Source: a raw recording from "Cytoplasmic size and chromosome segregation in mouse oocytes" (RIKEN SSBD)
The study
The authors artificially halve or double the cytoplasm of mouse oocytes, film them in meiosis I alongside controls, and ask whether cytoplasmic size affects the spindle, which forms without centrosomes, and the chromosomes.

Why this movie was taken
It is one recording of many, collected to compare oocytes of different cytoplasmic size. Whether this oocyte is halved, doubled or a control was not recorded; "L10" in the file name is unexplained. Left panel: confocal fluorescence, a maximum projection of 11 planes 4 µm apart, so depth is lost. Green (EGFP channel) is probably spindle microtubules and magenta (mCherry channel) probably chromosomes; both are inferred. Right panel: transmitted light, middle plane only. Field 53 µm, 0.119 µm per pixel. 199 frames, about 5.04 min apart, 0 to 998.3 min; the stage at time 0 is not recorded. Images are smoothed, with fixed contrast per channel, and bleaching is uncorrected. Sixteen frames are missing and black. Jumps of the whole field are probably the microscope re-centring. Nobody selected this movie for its content.

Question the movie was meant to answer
How do the spindle and chromosomes behave over time in this oocyte, as one case in a comparison across cytoplasmic sizes?

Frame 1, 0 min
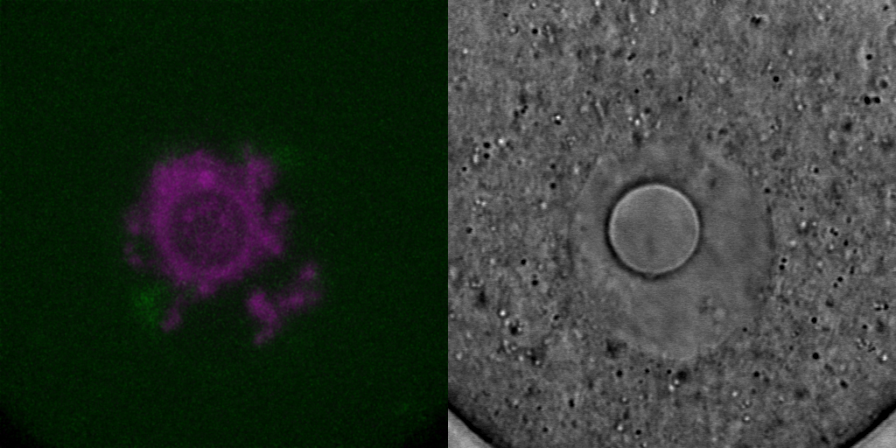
This is a fully grown mouse oocyte held in prophase of meiosis I, with its nucleus, the germinal vesicle, still intact. The nucleus is the smooth, roughly 25 µm region that excludes the granular cytoplasm, and the sphere inside it, about 11 µm wide, is the nucleolus. The presumed chromosome marker wraps the nucleolus in a ring, with further clumps out in the nucleoplasm. This resembles the "surrounded nucleolus" arrangement, which in other work goes with silenced transcription and readiness to resume meiosis. The faint signal over the nucleolus is probably chromatin above and below it, flattened by projection.

The presumed microtubule marker is diffuse through the cell, and no spindle exists. Two weak patches at the nuclear margin are probably microtubule-organizing centres, the acentriolar material that mouse oocytes use in place of centrosomes.

Normally, Cdk1 activation breaks down the nucleus, microtubules grow around the condensing chromosomes, and many organizing centres are gradually sorted into two poles. Bivalents then align, and anaphase sends one set into a small polar body. The experiment asks whether cytoplasmic volume, which sets the supply of spindle components and dilutes nuclear factors, alters this assembly and the fidelity of segregation. This oocyte's size class is unknown, and its edge shows only at the field's corners.

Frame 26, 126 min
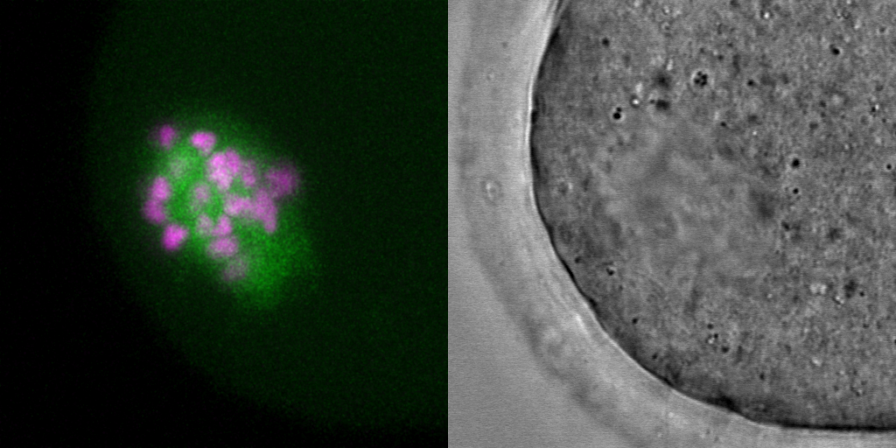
The oocyte has resumed meiosis and begun building its spindle. The nucleus stayed intact to 61 min, by which time some chromatin had spread into strands along its rim. At 66 min its outline was fading and the chromatin ring round the nucleolus had shrunk sharply; by 71 min nuclear boundary and nucleolus were gone, and that chromatin was a compact ball, later joined by the peripheral strands. This fits Cdk1-driven envelope breakdown, nucleolar disassembly and condensation. The chromatin brightened while its area fell and its total signal hardly changed, so compaction explains most of the brightening.

Microtubule assembly followed. Only small patches lay beside the chromosomes at 71–76 min; signal then climbed steadily around them from 86 to about 110 min, consistent with RanGTP-driven nucleation near chromatin plus organizing centres. The chromosomes are now separate compact bodies, probably bivalents, scattered over and within a microtubule mass about 23 µm long that extends past them on one side. The mass has no two clear poles and no plate: this is prometaphase.

The distance to the nearest visible cortex fell from about 34 to 21 µm before breakdown and reached about 14 µm by 126 min. This could be real migration, or rotation of the oocyte.

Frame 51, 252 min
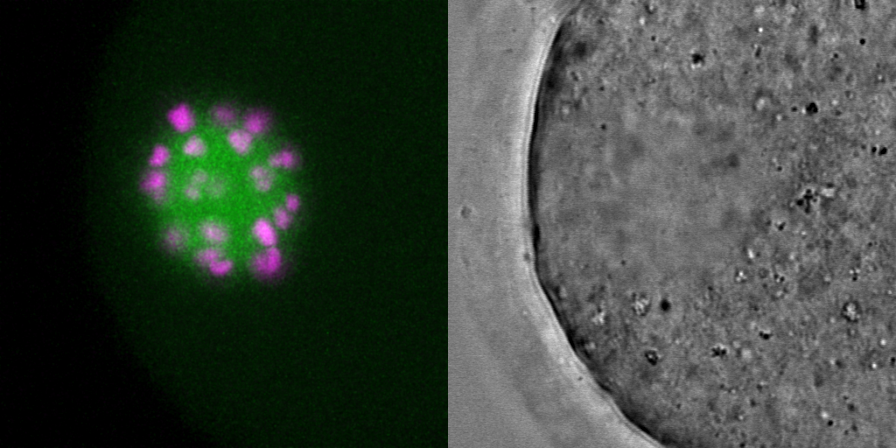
The chromosomes are moving from inside the microtubule mass to its surface, while the mass rounds into a ball without visible poles. Most of this happened by 166 min, when the one-sided extension had nearly gone. From 192 min the overall layout held while individual chromosomes shifted. Paired bodies, probably bivalents, now border a dense microtubule core roughly 18 µm across; the fainter ones over its centre probably lie above or below it.

In other mouse oocyte studies, microtubules and chromokinesin-like motors push chromosomes outward along their arms before the ball elongates, forming a "prometaphase belt" that favours later biorientation. That probably explains this spreading, but a bipolar spindle seen end-on would look similar in this projection.

The spindle region stays near the cortex, with no clear net approach, and still excludes granular organelles. There is no plate or anaphase. In normal oocytes kinetochore attachments are still unstable at this stage.

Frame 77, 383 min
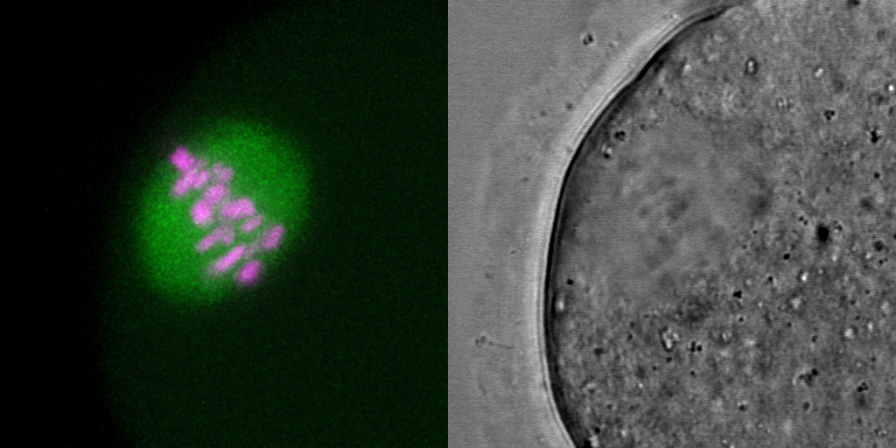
The spindle has become visibly bipolar, and the chromosomes are congressing to its middle, probably late prometaphase approaching metaphase I. At 297 min the chromosomes formed an open ring with microtubules projecting beyond it on opposite sides; by 318 min the ring had become a slanting band, and by 363 min an edge-on plate. This sequence fits a chromosome belt turning from nearly end-on to side-on, so part of the apparent elongation is probably rotation, and the earlier "ball" may already have had poles hidden by projection.

The spindle is now a broad barrel about 25 µm long. Bivalents lie mostly along its axis, some stretched (one reached about 7 µm at 363 min), as expected when kinetochores pull toward opposite poles while cohesin holds the homologues together. Alignment is still imperfect: the plate looks more staggered at 383 min, which could be chromosome oscillation or tilt.

The spindle lies a few micrometres from the cortex and roughly parallel to it. No homologues have separated.

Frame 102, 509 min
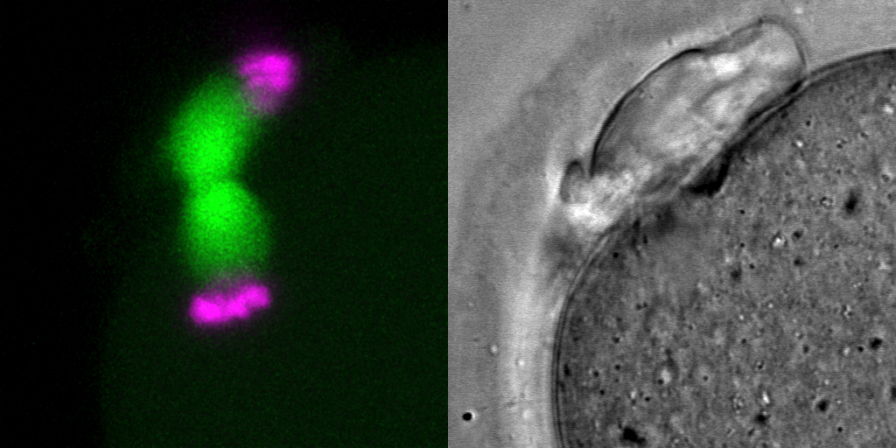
The oocyte has passed through anaphase I and is extruding its first polar body. At 464 min its chromosomes were still one unsegregated set; by 474 min, with one frame missing between, two sets stood about 18 µm apart, so separase-mediated cleavage of arm cohesin probably fell in that interval. Separation then reached 23, 26 and 28 µm at 479, 484 and 489 min, slowing as each set compacted and microtubules brightened into a central spindle. A few bodies trailed the polar-body set at 474–489 min, but the midzone between the sets was clear of chromatin, so no chromosome was left behind there.

Alignment looked incomplete before anaphase. The chromosomes' spread along the spindle axis rose from about 9 µm at 383 min to 14 µm at 403, fell to 10 at 439 and was again nearly 15 at 464. A plate tilted toward the viewer could contribute, but the spindle stayed about 24–25 µm long without the foreshortening that tilt alone should bring.

A lobed protrusion already stood at the surface at 474 min, beside a spindle lying roughly parallel to the cortex. The midzone stayed about 10 µm wide to 489 min, with a faint central gap that may be antiparallel overlap where the marker is excluded. It then narrowed to about 6 µm by 509 min at the polar body's border, as expected when an actomyosin ring squeezes the spindle toward a midbody.

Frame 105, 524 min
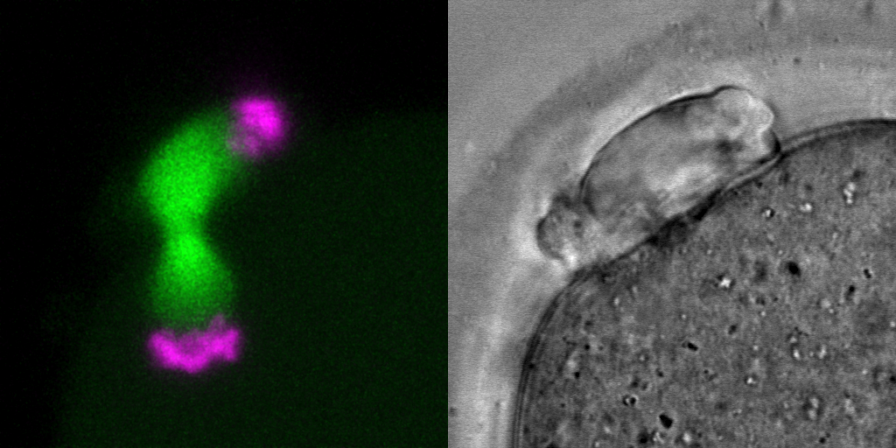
The oocyte is in telophase I, with the polar body still joined to it by a microtubule bridge. The two chromosome sets remain 27–28 µm apart, so anaphase elongation appears finished. The waist at the polar body's border goes on closing, from about 6 µm at 509 min to 5 at 519 and 4.5 at 524, as expected of continuing ring contraction, but microtubules still run through it, so abscission has not occurred.

The oocyte-side microtubules have changed from a rounded lobe into a cone that is brightest beside the waist and fades toward the chromosomes. This probably reflects loss of microtubules nearer the chromosomes while crosslinkers preserve the midzone bundle, a step toward a midbody.

The retained chromosomes change from a bar to a crescent open toward the midzone by 519 min, with fainter chromatin inside it. A tilted ring around the spindle is a likely explanation, though uneven poleward pulling could contribute.

The polar body still carries a smaller lobe beside its junction with the oocyte, much as when it first protruded, now rounded again after looking irregular. Local cortical contractility might shape it.

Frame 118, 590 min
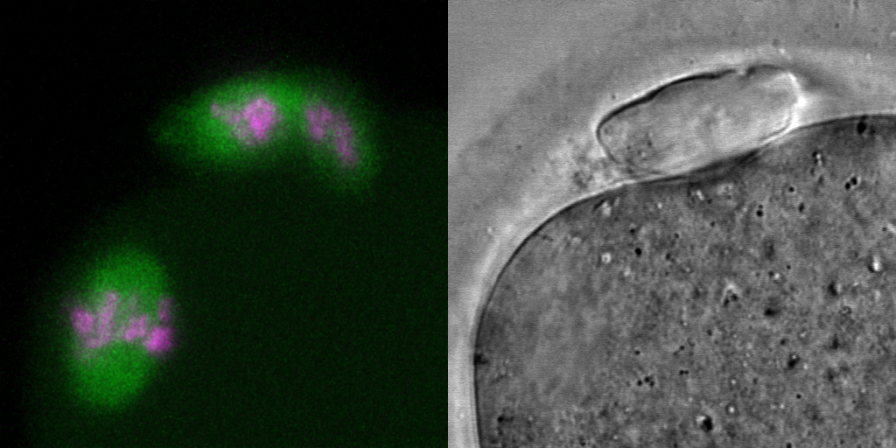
The oocyte has left meiosis I and gone directly into building a meiosis II spindle, with no nucleus visibly re-forming. The microtubule bridge thinned to about 3 µm by 539 min, became a faint thread at 545 and was undetectable by 550, although the membranes may still be joined. Meanwhile the retained set loosened into individual bodies, presumably sister-chromatid pairs, with microtubules spreading among them.

By 565 min a bipolar barrel about 22 µm long had appeared, far faster than in meiosis I. Other mouse oocytes show the same contrast, with several microtubule regulators more abundant in meiosis II (PMC7253481). One chromosome then sat at the cortex-facing pole; by 590 min none is clearly isolated, and most form a ragged central band, suggesting congression. Between 570 and 590 min the spindle turned from pointing at the nearby cortex to lying parallel to it and moved about 8 µm farther from the polar body's chromosomes. The polar body hardly moved, so whole-oocyte rotation is unlikely.

From about 565 min the polar body's chromosomes split into two groups, nearly 10 µm apart by 590 min, embedded in microtubules. This may be an abortive spindle; sister separation is not established.

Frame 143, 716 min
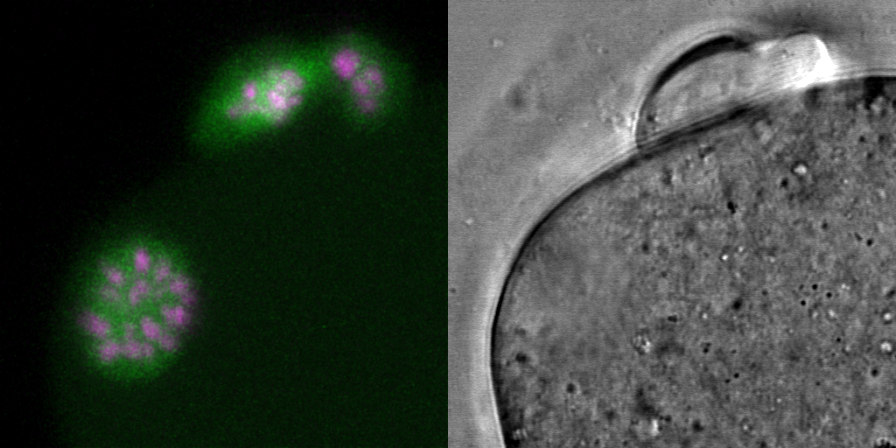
The oocyte's meiosis II chromosomes formed their tightest edge-on plate of this interval at 595 min, and the spindle has since probably swung toward an end-on view, with no sign of anaphase II. The band opens out from about 600 min, and by 655 min about 15 or more separate bodies, presumably sister-chromatid pairs, are spread over a microtubule disc roughly 13–17 µm across. Their spread is close to the earlier band's width, as expected of a plate viewed along the spindle axis. Poor congression or lost bipolarity could look similar in this projection.

The spindle stays at a nearly constant distance from the cortex, but its projected distance from the polar body's larger chromosome group shortens from about 29 to 23 µm by 640 min, reaches 32 by 686 and is 30 at 716. Sliding back and forth beneath the cortex, or slight rolling of the oocyte, could do this. Holding without segregation is compatible with approach to metaphase II arrest, which in other work depends on Emi2 restraining the APC/C until fertilization.

The polar body keeps two chromosome groups. The larger loosens into clumps, with microtubule signal concentrating among them by 676 min, but no orderly spindle emerges.

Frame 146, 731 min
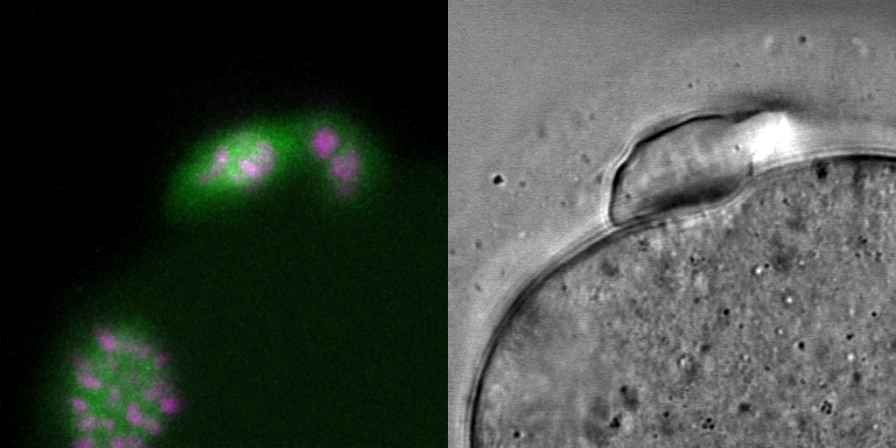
The oocyte still holds its meiosis II chromosomes without visible segregation, consistent with approach to metaphase II arrest. The presumed sister-chromatid pairs remain separate bodies spread through the microtubule disc, although its far edge has left the field by 731 min, so loss of alignment there cannot be excluded. Individual bodies shift position, and the whole set lies about 1–2 µm farther from the polar body's larger chromosome group, almost all of it after 721 min. Slight spindle tilt or sliding, or oocyte rolling, could each explain this.

The polar body keeps its two chromosome groups at an unchanged spacing, with microtubules still concentrated around the larger one. Some of its chromosomes look smoother and less distinct, but early decondensation cannot be told from defocus. Its outline flattens and becomes angular, and the oocyte surface beneath appears indented. Cortical tension or loss of volume might do this, but a different optical section through the body is at least as likely.

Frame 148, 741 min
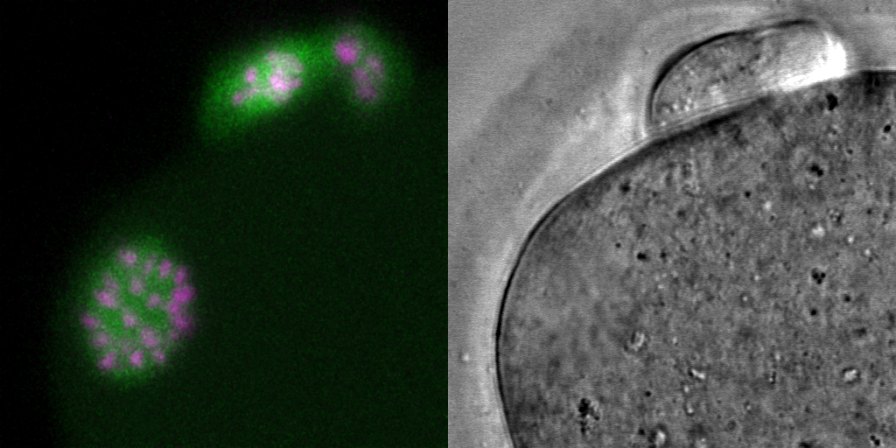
The oocyte is still holding its meiosis II chromosomes on the spindle, and the whole set is back in view without any sign of segregation. About 18 separate bodies can be picked out across a microtubule disc of roughly 14 by 16 µm. That is close to the 20 sister-chromatid pairs expected of a mouse oocyte, with overlap probably hiding some. Their fairly even spread supports a metaphase plate seen nearly end-on and removes the worry that chromosomes had strayed at the edge hidden at 731 min. They crowd along the side facing the oocyte interior, perhaps because the plate is slightly tilted. The distance to the polar body's larger chromosome group creeps up by a further micrometre, to about 32 µm, with the gap to the cortex unchanged, so a slow slide along the cortex or slight oocyte rolling seems to continue.

In the polar body, chromosomes again look like distinct lumps, which weakens the case for decondensation. Its outline is rounded and the oocyte surface beneath is smooth, so the earlier angular shape and indentation were probably a different optical section rather than contraction.

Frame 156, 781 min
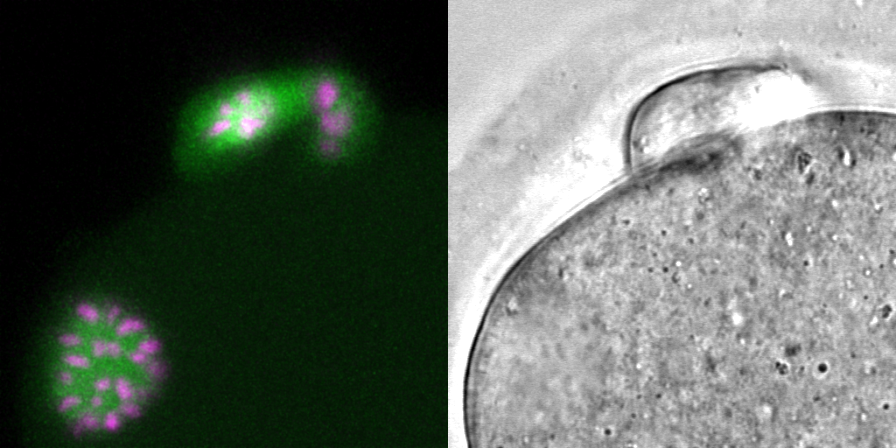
The oocyte is still holding its meiosis II chromosomes in place, as expected if it is settling into metaphase II arrest. About 20 short bodies, close to the expected number of sister-chromatid pairs, are spread across the microtubule disc at 781 min, and none has split into two sets. At 766 min the central bodies faded while much of the rim stayed bright, and they returned by 776 min. A thin, slightly tilted plate lying partly between the widely spaced optical planes would do this, which supports the end-on reading.

The spindle's projected distance from the polar body's larger chromosome group rose from about 32 to 34 µm, mostly between 746 and 761 min, then levelled off. Its gap to the cortex barely changed, so it probably slid along the cortex, or the oocyte rolled slightly.

The polar body keeps two chromosome groups at similar spacing. Microtubules still surround the larger one, but its chromosomes neither align nor clearly decondense.

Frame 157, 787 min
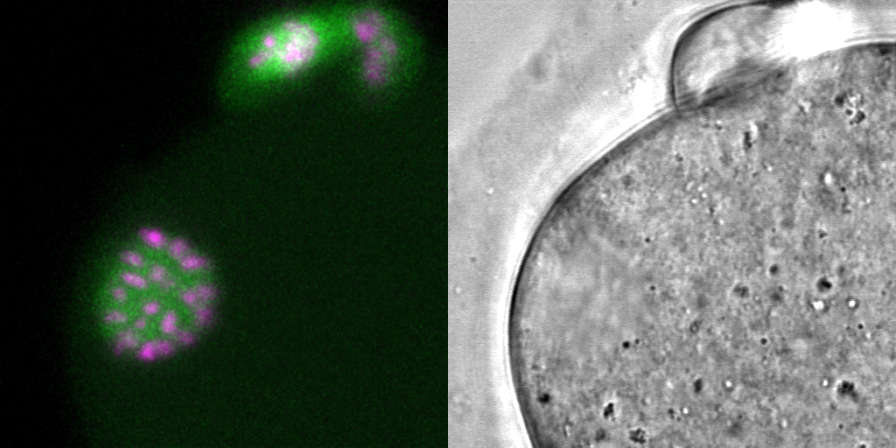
The oocyte is still holding its meiosis II chromosomes, with no sign of anaphase II. The spindle and polar body shift together by almost the same amount, as expected from microscope re-centring rather than migration. The spindle stays about 33–34 µm from the polar body's larger chromosome group and about 5 µm from the cortex, so the slide seen earlier has not resumed.

Roughly 20 short bodies, presumably sister-chromatid pairs, keep much the same arrangement across the microtubule disc, which is about 13 by 15 µm. In transmitted light, a smooth zone free of granular organelles lies at the same place beneath the cortex. This shows the spindle still excluding organelles, as it did in meiosis I.

The polar body keeps both chromosome groups, with microtubules concentrated around the larger one. The smaller group looks more strand-like than at 781 min, but slight tilt or defocus could account for that over five minutes.

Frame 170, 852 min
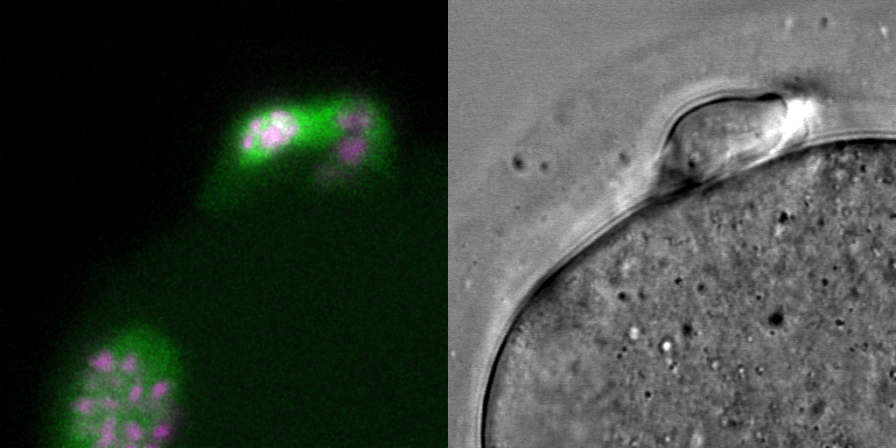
The oocyte keeps its meiosis II chromosomes unsegregated, but its spindle is probably tilting out of the end-on view. Until 807 min short bodies, presumably sister-chromatid pairs, fill a microtubule disc about 15–16 µm long. From 812 min microtubules begin to show beyond them and the visible length rises to 17–18 µm; by 842 min it is nearly 19 µm, and at 852 min microtubules form a cap about 4 µm deep on the side nearest the polar body. A tilted spindle would show microtubules beyond its plate like this, though asymmetric microtubule growth is possible. No second chromosome set appears, but part of the spindle is outside the field at 852 min.

The spindle's distance from the polar body's larger group holds near 34 µm to 817 min, then reaches about 37 µm by 842–852, so the drift has resumed while the gap to the cortex stays the same. Oocyte rolling could explain drift and tilt together, but the spacing of the polar body's groups hardly changes, so the spindle may instead be sliding and pivoting beneath the cortex.

The polar body flattens and tapers, perhaps losing volume or turning too. A microtubule band persists between its chromosome groups. The smaller group resolves into rounded clumps, so its strand-like look at 787 min was probably transient.

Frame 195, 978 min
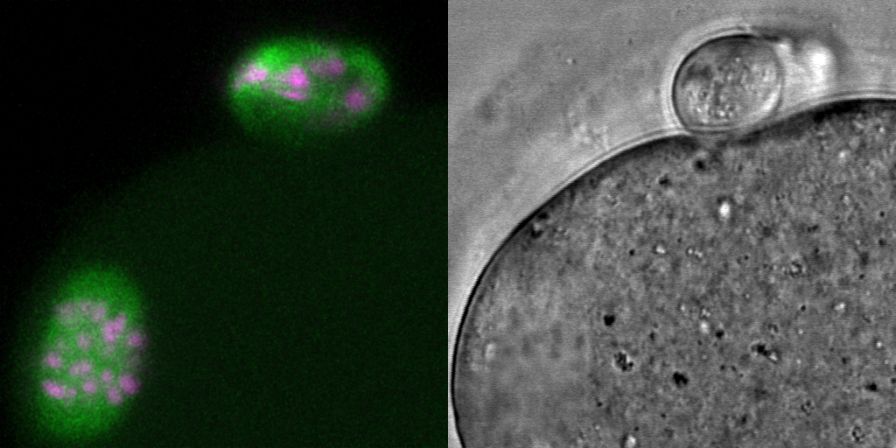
The oocyte's meiosis II spindle is clearly bipolar and still in metaphase. By 918 min the presumed sister-chromatid pairs form a tight edge-on plate, with microtubules on both sides. It then turns partly back, and at 978 min about 18–20 bodies again spread over a spindle roughly 20 µm long. This confirms that the earlier disc was a plate seen near end-on, and the single, unsplit set fits metaphase II arrest.

The polar body kept its layout while the spindle turned to edge-on, and the distance from the spindle to its larger chromosome group, after rising to 38–40 µm around 857–887 min, stayed within about 35–40 µm. The spindle therefore probably pivoted in place beneath the cortex.

Between 938 and 953 min the polar body lost its tapered extension and rounded up, perhaps through cortical relaxation or turning, so shrinkage is less likely. Just afterwards its larger chromosome group loosened, and by 978 min it lies in separate, streaked pieces with more dispersed microtubules. Weakly organized forces may be pulling them apart, but no ordered segregation is evident.

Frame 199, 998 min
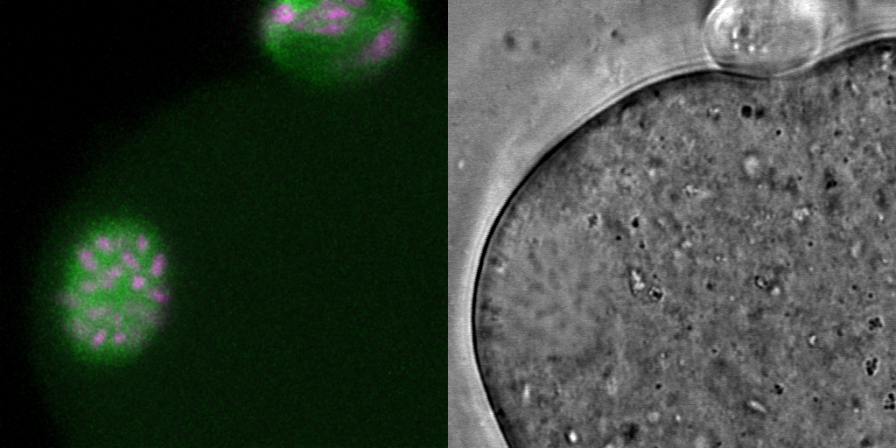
The oocyte ends the recording still in meiosis II metaphase, with its chromosomes unsegregated and no second polar body, as expected of metaphase II arrest. The spindle is probably tilting back toward the end-on view. Its visible length falls from about 20 to 17 µm as the microtubule caps beyond the chromosomes shrink, while roughly 20 short bodies, presumably sister-chromatid pairs, keep a 12 µm spread. Shortening of the spindle itself is less likely but possible. It stays beneath the cortex, and its distance from the polar body is almost unchanged despite a shift of the whole field. Small rods in its organelle-free zone in transmitted light may be the chromosomes themselves.

In the polar body, a compact clump remains joined to the middle chromosomes by faint streaks, without clear further separation, so disorganized tethering fits better than progressive pulling apart.

This oocyte thus completed one division without leaving a chromosome at the midzone, although the first minutes of anaphase I fell in a missing frame and the cell's size class is unknown.

